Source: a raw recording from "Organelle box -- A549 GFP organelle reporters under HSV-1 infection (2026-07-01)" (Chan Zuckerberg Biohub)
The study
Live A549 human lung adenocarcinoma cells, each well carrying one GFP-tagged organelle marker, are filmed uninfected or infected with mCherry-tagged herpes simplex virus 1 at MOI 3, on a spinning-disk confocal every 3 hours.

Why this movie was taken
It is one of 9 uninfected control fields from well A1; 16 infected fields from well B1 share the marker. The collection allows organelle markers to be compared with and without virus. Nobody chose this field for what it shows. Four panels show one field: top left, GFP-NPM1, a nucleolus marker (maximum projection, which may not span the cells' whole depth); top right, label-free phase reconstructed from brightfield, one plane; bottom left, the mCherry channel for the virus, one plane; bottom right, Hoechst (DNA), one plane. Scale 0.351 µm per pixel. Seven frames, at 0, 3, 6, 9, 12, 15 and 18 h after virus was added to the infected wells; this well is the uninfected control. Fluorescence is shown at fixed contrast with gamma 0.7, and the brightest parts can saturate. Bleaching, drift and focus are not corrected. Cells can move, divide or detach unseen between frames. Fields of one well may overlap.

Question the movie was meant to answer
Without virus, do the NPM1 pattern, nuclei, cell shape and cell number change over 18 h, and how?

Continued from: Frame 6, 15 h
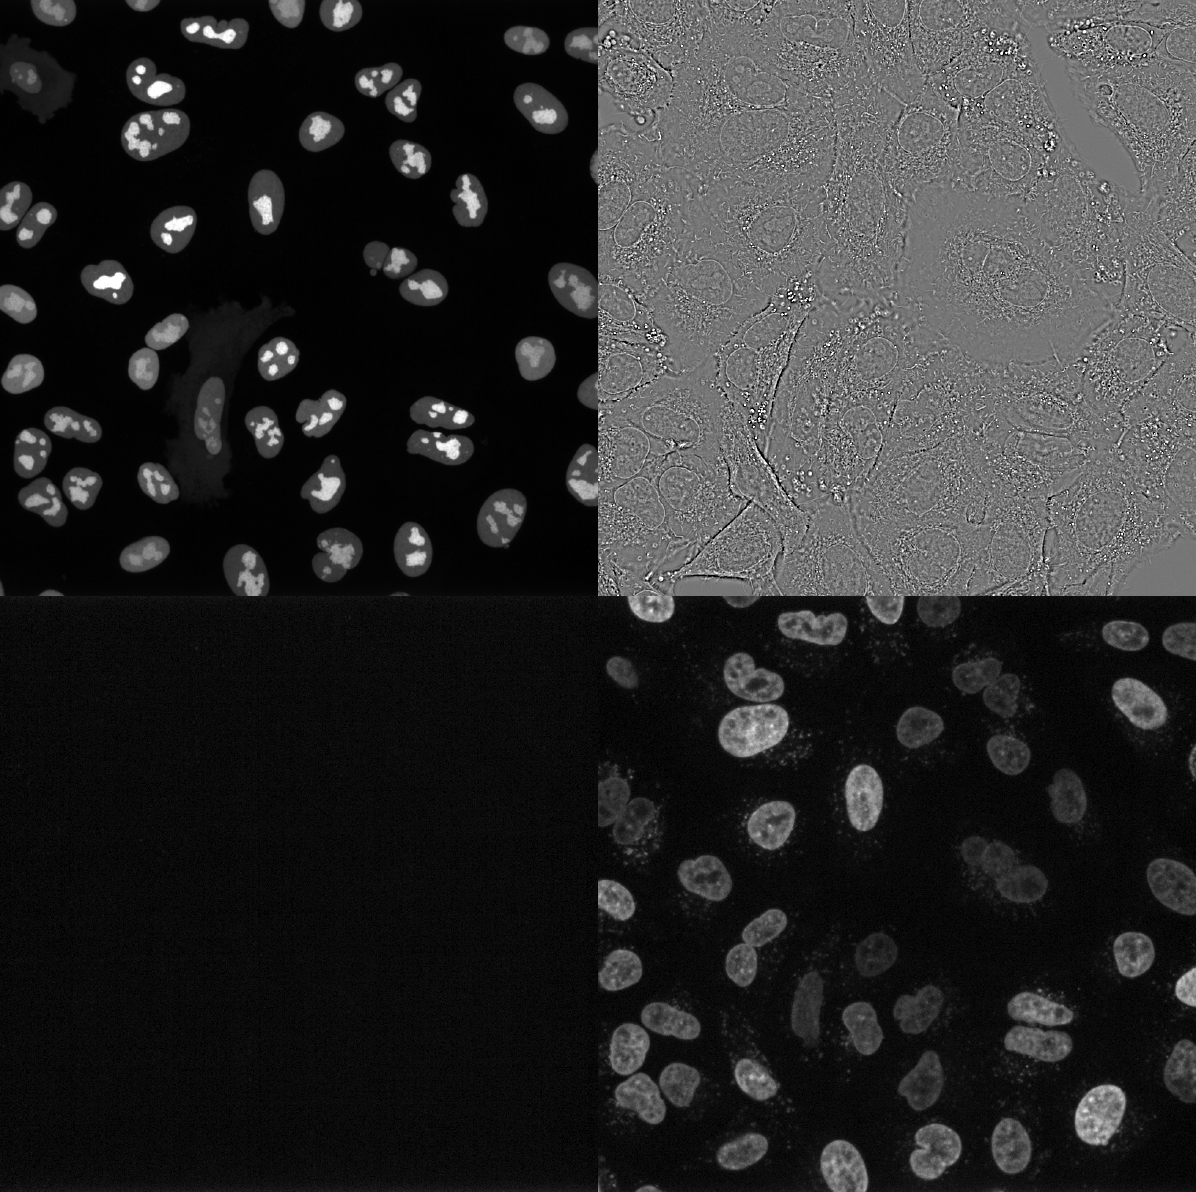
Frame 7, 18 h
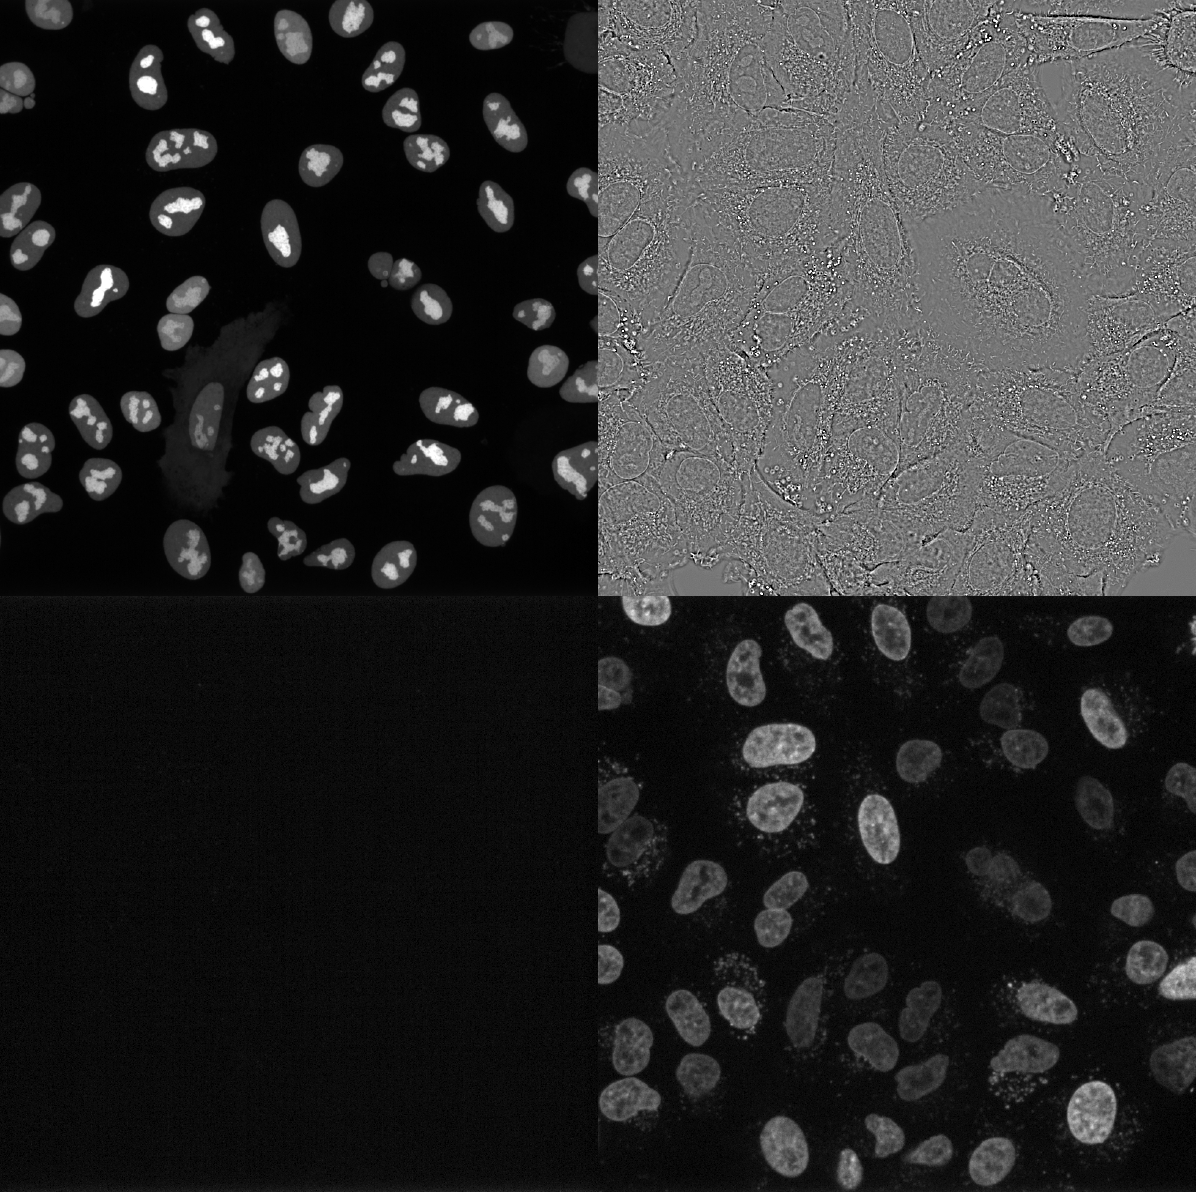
Division and mitotic nucleolar turnover are continuing. A rounded cell near the edge, held by radiating retraction fibres, has dim NPM1 throughout its body and is probably in mitosis, although its chromatin is mostly out of view. The large bilobed nucleus near the lower edge has probably been replaced by two small, irregular, nucleolated daughters whose NPM1 together matches that of the parent nucleus. The parallel daughters from 15 h have separated and kept bright nucleoli.

The formerly diffuse-NPM1 cell still holds cytoplasmic NPM1, which has risen by about half since 15 h while the nucleoplasm dimmed slightly. Its nucleus has lost the knob and shows modest nucleolar bodies. In lamin-deficient cells, ruptured nuclei regain their signal with a half-time of about an hour, and repeat ruptures recover more slowly (PMC4962089). A single, quickly repaired rupture therefore seems less likely; repeated leakage or altered transport remains possible.

The second cell with cytoplasmic NPM1 at 15 h has probably reimported it: its cytoplasm is now nearly clear, and two adjoining nuclei with micronuclei lie at that edge, suggesting a division with lagging chromosomes. The dim-nucleolus pair stays dim. The three nuclear bodies share one broad, flat cell, supporting multinucleation. Neighbours spread into the upper gap, and mCherry remains empty. Over 18 h, uninfected cells divide and crowd while most interphase nucleoli persist.

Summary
NPM1 reports nucleoli, where ribosomal RNA is made and ribosomal subunits are assembled. The protein concentrates in the granular component and exchanges with the nucleoplasm. In these A549 cells, most interphase nucleoli lasted while changing shape. One cell kept its large compact nucleolus from 0 to 18 h.

Nuclei were lobed at 0 h, and several were smoother by 3 h while others kept their clefts. Mitosis then accounted for most NPM1 dispersal. At 6 h a metaphase cell had NPM1 throughout its cytoplasm and no nucleoli, while two probable sisters held scattered nucleolar fragments. At 9 h rounded metaphase, probable prophase and telophase cells coexisted. The 6 h sisters had fewer, larger nucleoli by 9 h, and the 9 h telophase pair had nucleoli by 12 h. The cell in metaphase at 12 h had become two nucleolated daughters by 15 h. Re-import and rebuilding therefore fit within a three-hour interval. Cells spread and crowded, and bare substrate fell from roughly a quarter of the field to a few per cent by 18 h.

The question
Yes, all four features change without virus. NPM1 leaves nucleoli reversibly in dividing cells (6, 9 and 12 h, with recovery at 9, 12 and 15 h), but the population shows no lasting nucleolar loss: the typical nucleolus-to-nucleoplasm ratio stays near 4 to 5. Nuclear lobing is partly reversible (0 to 3 h), and cells spread, round up and re-spread. Visible nuclear bodies rise from roughly 30 to somewhat over 50 (0 versus 18 h), through division and perhaps migration. One cell acquired cytoplasmic NPM1 without visible mitosis (15 and 18 h). mCherry stays empty.

The movie answers the question clearly for pattern and shape, but only partly for number and rates: it is one field, with three-hour gaps, open borders and single-plane Hoechst.

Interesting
1. The cell with diffuse NPM1 had cytoplasmic NPM1 at 15 and 18 h around one uncondensed nucleus of unchanged size. Nuclear NPM1 fell by about a third at 15 h, and cytoplasmic NPM1 rose again by about half at 18 h, although the nucleus stayed brighter throughout. This could mean repeated envelope leakage or altered transport; mitotic slippage fits less well. I am confident of the redistribution but not of the cause. An NLS reporter, cGAS or BAF recruitment and minute-scale imaging would separate these.

2. Low nucleolar contrast may be inherited. Two such cells at 6 h probably entered mitosis at 9 h, and four similarly dim nuclei lay nearby at 12 and 15 h, with at least one pair unchanged at 18 h. Parents and probable daughters alike have a ratio of about 1.9, with raised nucleoplasmic NPM1 rather than little NPM1 overall. Lineage-specific NPM1 retention, reporter level or rRNA output could explain it. Confidence is moderate, because the divisions were not followed throughout. Dense tracking with 5-EU labelling and endogenous NPM1 staining would test it.

3. One body in the three-body cluster showed no clear nucleolus for 18 h beside nucleolated partners sharing its cell. It may lack ribosomal DNA after missegregation, or import NPM1 poorly. The persistence is fairly certain, the explanation is a guess. rDNA FISH, UBF staining and an import reporter would distinguish them.

